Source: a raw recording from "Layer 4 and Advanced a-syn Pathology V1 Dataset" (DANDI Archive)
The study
Alpha-synuclein preformed fibrils, which seed Lewy-like aggregates, were injected into mouse primary visual cortex (V1). Neuronal calcium was then imaged in vivo to follow layer 4 activity 3-6 months after injection and, in other mice, activity at an advanced stage of pathology.

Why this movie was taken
It is one of many runs, with visual stimulation or spontaneous activity, collected across mice and ages. This one is live Scnn1a-Cre:GCaMP8s mouse 1388, 3 months after injection; the file does not say whether it got fibrils or was a control. The run is labelled DG, read as drifting gratings; stimulus times are not stored. Two-photon imaging of GCaMP8s, mainly in layer 4 excitatory neurons; it brightens when they fire and does not label aggregates. Left: fluorescence. Right: dF/F in the same field against each pixel's 30th percentile in this clip, 0% (black) to +78% (white); fine speckle is noise, embossed edges are tissue motion. The clip covers 59.6 s, 150 frames 0.4 s apart, each averaging 4 raw frames (10 Hz), excerpted from raw frames 195-794 of 1500. Frames are rigidly aligned and smoothed, with fixed contrast. Scale not recorded; the picture may be rotated or mirrored.

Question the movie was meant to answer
Which cells in this field, if any, change their calcium signal during the run, when, and are the changes isolated or shared?

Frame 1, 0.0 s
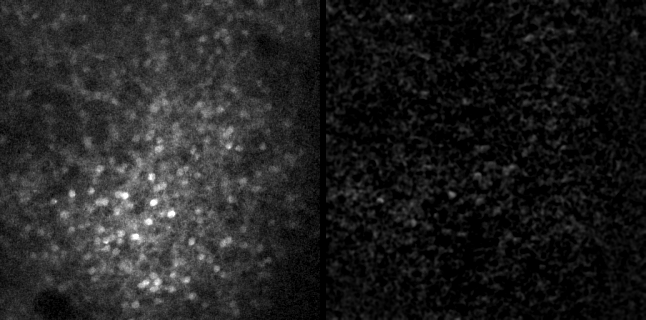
Layer 4 of V1 is the main cortical entry point for visual input: its small excitatory cells receive thalamic axons and pass the signal to one another and up to layers 2/3. Scnn1a-Cre confines GCaMP8s mostly to these cells, and the frame shows them as many small, closely packed somata in a hazy neuropil of dendrites and axons, with a dark round gap near one edge that is probably a blood vessel. When a cell fires, calcium enters through voltage-gated channels and binds the sensor, which brightens within tens of milliseconds and fades over a few hundred, so 0.4 s averages blur single spikes but keep bursts. In mouse V1 generally, gratings drive subsets of cells tuned to orientation and direction, whereas arousal or locomotion can shift many together. Seeded alpha-synuclein could disturb synapses or excitability, but this animal's treatment is unknown.

At this moment the population is near its resting level. Only a few soma-sized spots in the central, well-labelled zone rise weakly above baseline, scattered rather than joined, which suggests sparse firing or the tails of earlier transients. The brightest somata in fluorescence mostly show little dF/F, so their brightness probably reflects high expression, good focus or steady calcium rather than a current burst.

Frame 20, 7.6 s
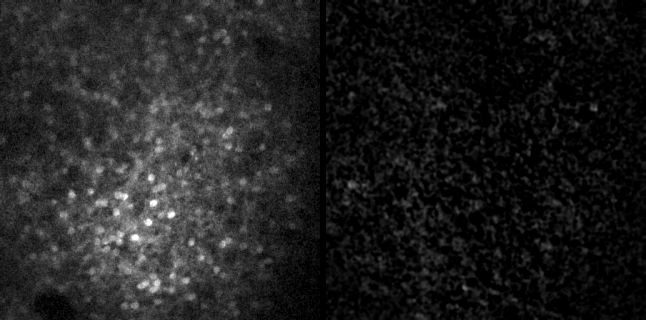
Layer 4 stays near rest through these 7.6 s, with weak activity passing among different single cells rather than recruiting a group. The central soma that stood out at the start is still slightly raised at 1.2 s and lost by about 2.4 s, as expected for a decaying calcium transient. Other soma-sized rises appear briefly elsewhere, including one near an edge at 1.2 s. Now an isolated cell on the sparsely labelled flank has brightened in both fluorescence and dF/F, about 27% above its surroundings, so it has probably just fired; a weaker rise on the opposite flank is less certain. Most of the brightest somata hold steady, supporting high expression or steady calcium over bursting.

The tissue-wide signal also falls at 2.4 and 6.4 s and recovers between. The well-labelled tissue loses about a tenth of its signal each time, the vessel gap only a few percent, and steady somata stand out more from their surroundings during each dip. A change in light level would dim somata and surroundings alike, so shared neuropil activity is the likelier source, though a small focus change is not excluded. Two dips are too few to tie to a grating.

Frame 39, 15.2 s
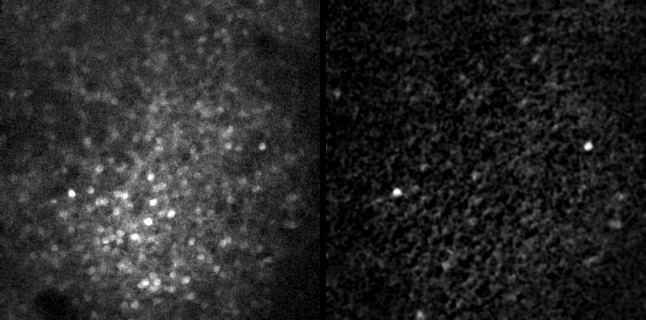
Layer 4 now shows its clearest firing so far, still carried by separate cells rather than a shared wave. At 11.2 s a few somata in the well-labelled zone rise together, one sharply, then fade by 12.8 s, consistent with brief bursts. A cell at that zone's outer edge is then raised at 12.8 and 14.0 s and becomes intense at 15.2 s. On the opposite flank, a different cell from the one at 7.6 s is silent at 12.8 s, strong at 14.0 s and still bright at 15.2 s. GCaMP8s should fade within that gap, so both cells probably kept firing or fired again.

Their different onsets and quiet neighbours argue against network-wide recruitment. Similar tuning or overlapping inputs could explain the overlap, as could chance. A cell at the field's border rises repeatedly from 11.2 s, but its position makes motion harder to exclude. The broad rise at 8.8 s is gone by 10.0 s and remains ambiguous.

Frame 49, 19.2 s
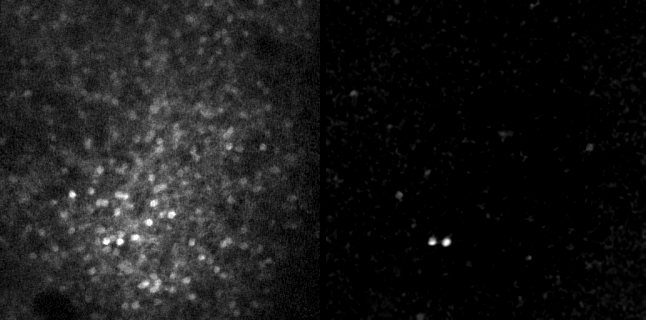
Activity in layer 4 passes to a different pair of cells while the earlier two quieten, so firing remains sparse. The cell at the outer edge of the well-labelled zone fades gradually from 15.2 s. The opposite-flank cell weakens by 16.0 s, then peaks again at 17.2 s before declining, which supports renewed firing rather than one slow transient.

Inside the well-labelled zone, a soma quiet at 16.0 s rises by 17.2 s and stays intense through 19.2 s, outlasting a single GCaMP8s transient and implying sustained or repeated spiking. Its close neighbour joins about 1.5 s later, clearly by 18.8-19.2 s. Both also brighten in fluorescence, and their separate onsets argue against signal spillover. Recurrent excitation or shared thalamic input could link them, but one overlap may be chance; in mouse V1 generally, neighbours often differ in tuning.

The rest of the tissue dims by about 12% between 16.8 and 19.2 s. The vessel gap changes far less and steady somata stand out more from their surroundings, so a fall in shared neuropil activity explains this better than a loss of light; a small focus change remains possible. The neighbour rises against that drop.

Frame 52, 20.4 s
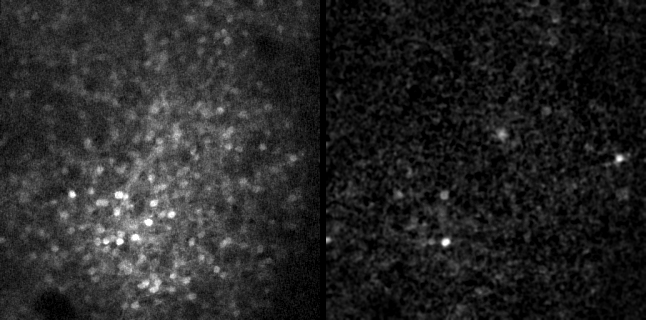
The neighbouring pair in the well-labelled layer 4 zone now separates. One cell loses most of its signal from 19.2 to 20.4 s, as expected once a burst stops and calcium is cleared, while the other stays intense. Because GCaMP8s fades within a few hundred milliseconds, the persistent cell is probably still spiking. Its slight dip at 19.6 s matches the low point of the whole field, so it need not be a pause. This divergence weakens the idea that a shared input tightly controls both.

A distant cell on the sparsely labelled flank, partly raised at 20.0 s, is bright in fluorescence and dF/F by 20.4 s, so it has probably just fired. A soma within the well-labelled zone rises more modestly. A softer central spot, building since about 17.6 s, reaches its strongest at 20.4 s and could be an active cell slightly out of focus; its slow climb is unlike the abrupt onsets of the others.

The labelled tissue recovers by 20.4 s, about 4 s after its previous high. Returning neuropil activity is the likelier cause and could inflate the weaker rises.

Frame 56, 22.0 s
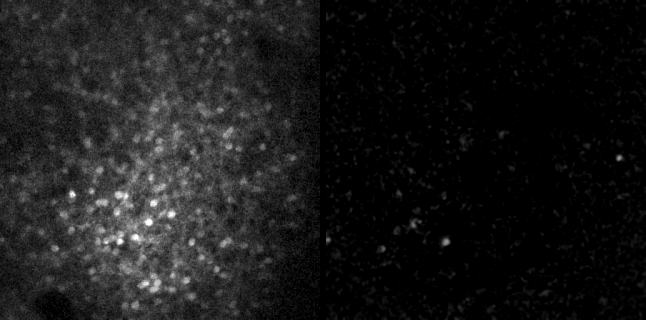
The flank cell of layer 4 winds down over this interval while the persistent cell in the well-labelled zone eases only slightly. The flank cell peaks at 20.8 s and has lost about half of its signal by 22.0 s. The persistent cell holds about 50% above its surroundings through 21.6 s and is still 40% above them at 22.0 s, so most of its apparent fading is the fall of the tissue around it. The flank decline is slower than one GCaMP8s decay, so its firing probably tapers rather than stopping abruptly, and the other cell is probably still spiking.

Weaker activity appears elsewhere in the same zone. One soma strengthens at 20.4-20.8 s and fades over the next second. A small, diffuse patch becomes clearer from 21.2 s and is still visible at 22.0 s, as is a separate soma-sized spot. The patch could be overlapping somata or nearby neuropil. The soft central spot lasts until 21.6 s, supporting a real but perhaps out-of-focus source.

The labelled tissue, sparse margins included, darkens progressively to 22.0 s. The patch and spot persist against that drop, so they are less likely to be products of it.

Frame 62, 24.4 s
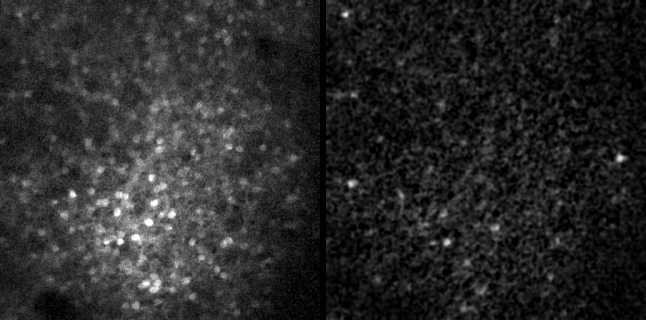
Layer 4 returns to sparse firing, with separate cells active at different times. The persistent cell in the well-labelled zone weakens to 22.4 s but never falls silent, and strengthens again by 24.4 s, so its spiking probably continued at a lower rate. A nearby soma rises abruptly at 23.2 s and then fades, consistent with a short burst.

The flank cell drops to about a quarter of its peak by 23.2 s, then recovers from 23.6 s and is bright at 24.4 s, which supports renewed firing, about 4 s after its first burst. A cell on the opposite flank and another near a corner of the field climb weakly before becoming distinct at 24.4 s. The three bright peripheral cells reach a high together then, after slightly different onsets; shared drive is possible, not shown.

The labelled tissue bottoms at 22.4 s and then brightens, so its highs at 16.8, 20.8 and now 24.4 s come about 4 s apart. A regularly timed stimulus could set that pace, but the stimulus times are missing. The brightening inflates these rises but not their contrast with neighbours. Streaked signals beside some somata at 24.0 s are probably motion.

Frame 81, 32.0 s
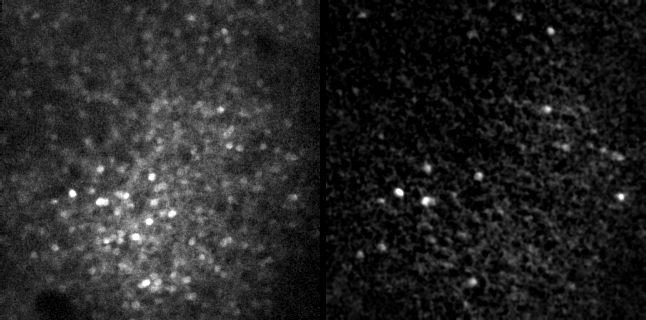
Layer 4 moves from a lull into a synchronous recruitment and then a staggered one. By 25.6 s the persistent cell and most others have quietened, though one flank cell stays lit. At 26.4 s many somata rise within a single 0.4 s step, taking the active share of the 85 most responsive cells from about 2 to 17; most lie in the sparsely labelled region, while a cell in the well-labelled zone becomes intense in both fluorescence and dF/F. Near-simultaneous onsets fit a common input to a subset, such as a grating or an arousal change, but stimulus times are missing.

Most of the sparse-region rises weaken by 28.0 s, but new cells follow. The intense cell's touching neighbour joins by 28.0 s and outlasts it, holding 40-50% above its surroundings to 32.0 s, probably by continued spiking. A sparse-region cell builds from 27.6 s to a peak at 28.4 s and stays raised to 32.0 s, a second joins at 28.4 s and peaks again near 31.6 s, and a cell at the zone's outer edge strengthens from 30.0 to 32.0 s.

The haze around the sparse-region cells at 26.4-26.8 s is stronger there than lower in the field, fitting local neuropil activity, though a focus shift is not excluded.

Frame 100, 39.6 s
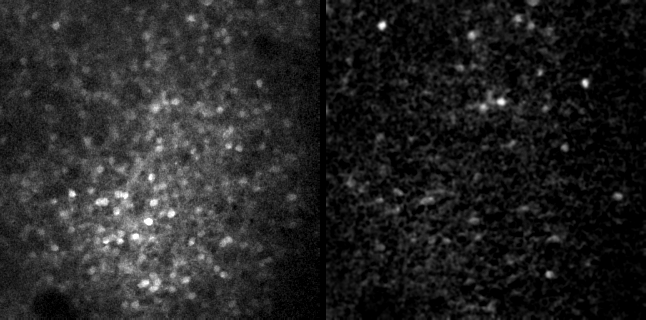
Layer 4 activity changes hands: the cells that dominated at 32.0 s wind down, and a second shared recruitment brings in a largely different set. The outer-edge cell and the touching pair are joined at 32.4-33.6 s by a smaller soma beside them. The smaller soma and one member of the pair then fade, but the other member stays about 30-40% above its surroundings at 36.0-37.6 s, so it has probably kept spiking for some 10 s.

Between 35.6 and 36.4 s about ten somata turn on together. The strongest is a flank cell, starting at 35.6 s, and a corner cell follows within 0.8 s. The weaker rises fade by 38.0 s, while these two remain bright at 39.6 s, far longer than one GCaMP8s decay, implying sustained or repeated spiking. At 38.4 s a haze with soft spots appears at the upper border of the well-labelled zone; by 39.6 s one spot persists and an adjacent soma is intense, consistent with local recruitment or active neuropil.

A change of grating could swap tuned subsets this way, and the close onsets at 36 s would fit one, but without stimulus times it remains a guess. Tissue motion is larger than usual near 36.4 s, which weakens the faintest rises; streaks at 39.6 s are probably motion.

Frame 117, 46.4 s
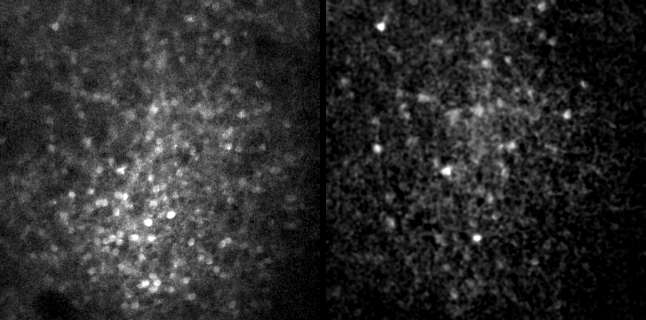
Layer 4 passes through another lull, broken by a small pulse, and then recruits a new, broader set of cells, while one cell stays active throughout. Around 40.0-40.8 s the upper-border cluster and flank cell are still raised and several well-labelled somata join them, probably with brief bursts. Most have faded by 42.8 s. About ten cells lift briefly at 44.0 s as the tissue brightens, mostly different ones, and subside by 45.6 s. The corner cell remains bright in every frame, so it has probably kept spiking for about 10 s; its signal swells around 40, 44 and, more weakly, 36.8 s, as if driven at intervals of about 4 s.

From 46.0 to 46.4 s separate somata in the well-labelled zone and on both flanks turn on together, amid haze concentrated in the upper-central neuropil. Shared thalamic drive or arousal could recruit cells and neuropil together. Hardly more of the steady somata than usual lose contrast at this moment, so a depth shift is unlikely to produce most of the rise, though movement may add to it.

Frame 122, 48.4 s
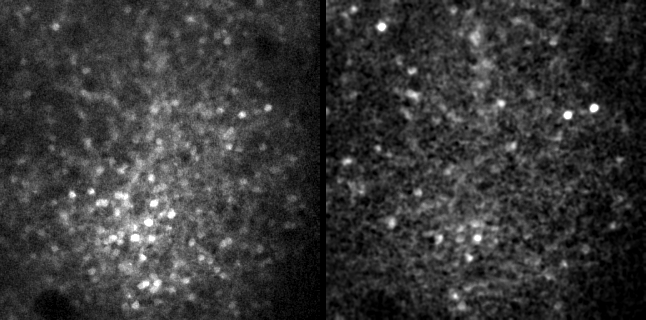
Layer 4 keeps broadening after 46.4 s rather than settling: active somata rise from about 15 to 23 of the 85 most responsive cells by 48.4 s, the highest count so far, while a few cells become intense. The upper-central haze thins slightly by 47.2 s and then spreads through the well-labelled zone, where it is strongest at 48.4 s, so neuropil and somata rise together, as shared input or arousal would produce. One flank cell becomes intense at 46.8 s and holds. A nearby cell, silent until 47.2 s, switches on within one 0.4 s step at 47.6 s and brightens in fluorescence too. The delay argues against spillover; shared tuning or input is possible, but one pairing may be chance.

A soma in the upper part of the well-labelled zone fades from 47.6 s, so its burst has probably ended. Lower in that zone, another stays bright while small neighbours rise gradually around it, perhaps from local recruitment. The corner cell has now been active for about 12 s, implying sustained spiking or otherwise raised calcium.

The tissue-wide brightening, and probable motion streaks at 48.4 s, weaken the case for the faintest rises.

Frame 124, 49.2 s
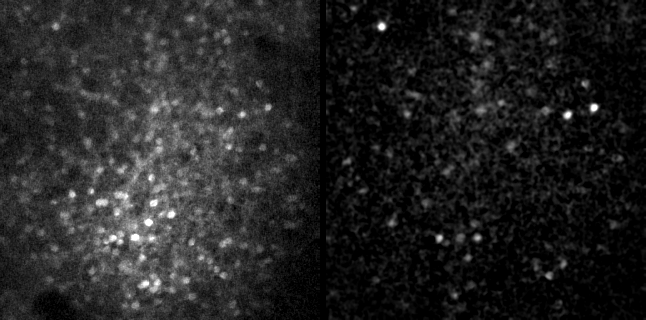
Layer 4's shared background signal falls away while most active cells keep firing. Of about 23 responsive somata active at 48.4 s, some 19 remain raised over their surroundings at 49.2 s. The flank pair stays intense as the tissue around it darkens, so both have outlasted a single GCaMP8s decay and are probably still spiking; their continued overlap makes shared drive somewhat more plausible. A third soma near them emerges at 48.8 s, weakly: it is the flank cell that fired strongly at 36-42 s. The corner cell holds on after nearly 13 s.

In the lower well-labelled zone, the strongest soma dims, but its contrast with its surroundings stays near 50%, so it is probably still firing and owes its fading mainly to the neuropil around it. A neighbour becomes comparably bright. Farther toward the zone's edge, two somata become distinct at 48.8 s and persist against the drop, suggesting brief new firing.

The well-labelled tissue and the upper margin dim by more than a tenth, but the vessel gap and the most poorly labelled corner hardly change. That points to falling neuropil activity rather than light level. Many faint rises vanish with it, along with the streaks, so they were probably not separate bursts.

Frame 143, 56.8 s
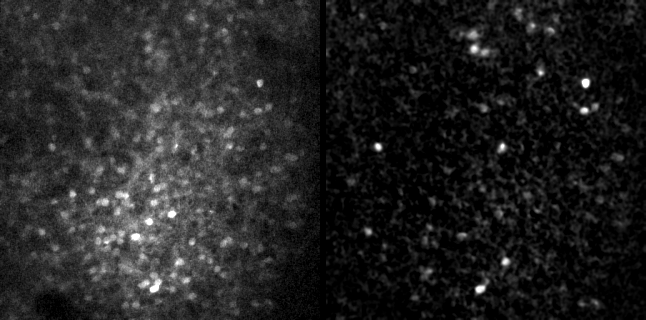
Layer 4 passes its activity through two successive sets of cells, each mixing newcomers with cells that fired before. The long-active corner cell weakens from 49.6 s and is nearly lost by 54.4 s, while one member of the flank pair fades before the other, so their firing probably tapered separately. Meanwhile, three somata on the far side of the well-labelled zone come on in sequence: one by 50.4 s, the lowest most intense at 52.8 s. Two of them, the outer-edge cell and the smaller soma beside it, were also active together at 32.4-33.6 s, so shared tuning or input is plausible for that pair. All three stay raised through the deep tissue-wide dip at 54.4 s, supporting sustained spiking, then weaken by 55.6 s.

Between 55.2 and 56.4 s another shared recruitment follows, lifting the active cells from about 6 to 19 of the 85 most responsive. The strongest is the flank cell that fired at 36-42 s; it jumps within 0.4 s at 55.6 s together with an upper-central cluster, while the tissue is still dark, so real firing is likely. By 56.8 s a different cell lying between the flank pair is bright, as are scattered somata elsewhere. A grating or arousal could drive this turnover, but the lack of stimulus times leaves it open.

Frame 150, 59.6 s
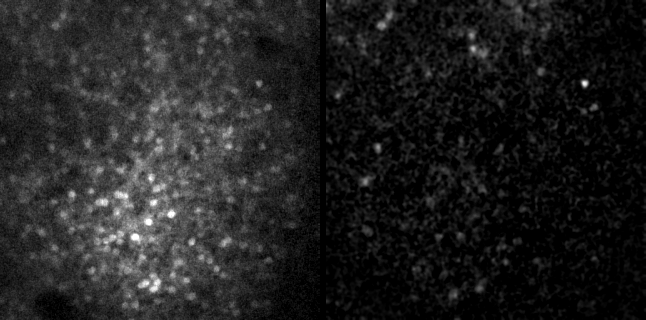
Layer 4 ends the clip by shedding most of the cells recruited by 56.8 s, the active count falling from about 19 to 8. The central soma, the two lowest active somata and the flank soma just below the most intense cell fade over about 1.5-2.5 s. The tissue-wide drop at 58.4-59.2 s exaggerates this, but they do not regain their strength as the background recovers at 59.6 s, so their firing probably subsided.

The intense flank soma declines slowly and stays the brightest, while the upper-central cluster weakens but persists. Both outlast one GCaMP8s decay, implying continued spiking. A cell on the opposite flank emerges by 59.2 s and holds, and paired spots appear near a corner at 59.6 s; the latter coincide with upper-field haze, so motion or focus remains possible.

Across the clip, sparse early activity gives way to repeated shared recruitments near 26.4, 36.4, 46.4-48.4 and 56.4 s, each with a mostly different set of cells. The tissue-wide signal also rises and falls about every 4 s, most highs falling within about a second of the same phase. A regular grating cycle could pace this, but without stimulus times neither that nor an alpha-synuclein effect can be established.

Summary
Layer 4 excitatory cells receive thalamic input and pass it to one another and to layers 2/3. Spiking lets calcium in, and GCaMP8s reports it in each soma. Here the population starts near rest and fires sparsely, with activity passing among small, changing sets of cells: of the 85 most responsive somata, no more than about six are active together before 26 s. Separate cells burst at 11.2-17.2 s. A neighbouring pair in the well-labelled zone lights at 17.2-19.2 s and diverges by 20.4 s, one member staying active beyond 25 s. After a lull at 25.6 s, about 15 cells switch on within 0.4 s at 26.4 s, followed by staggered recruitment to 33.2 s. Further shared onsets come at 36.0-36.4 s, when a flank cell and a corner cell begin long responses, at 46.0-48.4 s, when up to 23 cells are active, and at 55.2-56.4 s. Each brings a mostly different set, though some cells return. Most fade by 59.6 s. The tissue-wide signal meanwhile rises and falls about every 4 s. Many somata stay steady throughout.

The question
Largely answered. Individual cells clearly change: the neighbouring pair at 19.2 s, the scattered cells at 32.0 s, and the flank pair and corner cell at 48.4 s stand out in both fluorescence and dF/F. Before 26 s changes are mostly isolated. Afterwards they are partly shared, with near-synchronous onsets at 26.4, 36.4, 46.4 and 56 s, then individual durations. The tissue-wide swings are probably mostly neuropil activity: the vessel gap changes far less than labelled tissue, and steady somata lose contrast as the tissue brightens, which a change of light would not cause. Focus and motion still add uncertainty to faint rises. The 4 s rhythm fits a regular stimulus cycle: it also appears in two of three other grating runs examined, including one from this mouse, but not in two spontaneous runs. It is only modestly above chance in this clip, and stimulus times are missing, so grating responses are likely but not proven. Without treatment and a comparison group, no alpha-synuclein effect can be inferred.

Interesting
1. Some cells stay raised far longer than GCaMP8s decay, notably the corner cell for about 13 s from 36.4 s and one of the touching pair for about 14 s from 28.0 s. The corner cell swells about every 4 s, so repeated stimulus-driven bursts are one explanation; slow calcium clearance or a depth shift are others. I am confident of the duration but not the cause. Simultaneous cell-attached recording, with a red structural marker to track depth, would separate these.

2. Cells return in partly repeating combinations. A flank cell fires at 35.6-42 s and again from 55.6 s, and the outer-edge cell and its smaller neighbour are active together at 32.4-33.6 and 50.4-55 s, whereas other neighbours separate, as at 19.2-20.4 s. Shared tuning is speculative. Repeated gratings with logged times, plus signal and noise correlations against distance, would test it.

3. Neuropil may carry the most regular signal. In layer 2/3 of mouse V1, neuropil responses to gratings were more reliable than those of neighbouring somata (PMC5519560). The 4 s swings could be the same in layer 4, but this needs stimulus times.

4. Several of the brightest somata hardly change. They may have high expression, raised resting calcium or near-constant firing, which the percentile baseline would hide. Steadiness is fairly certain; the cause is not. Calcium-independent red co-label, nuclear-filling checks and fluorescence-lifetime calcium imaging would help, ideally with post hoc phospho-synuclein staining in fibril and control mice.

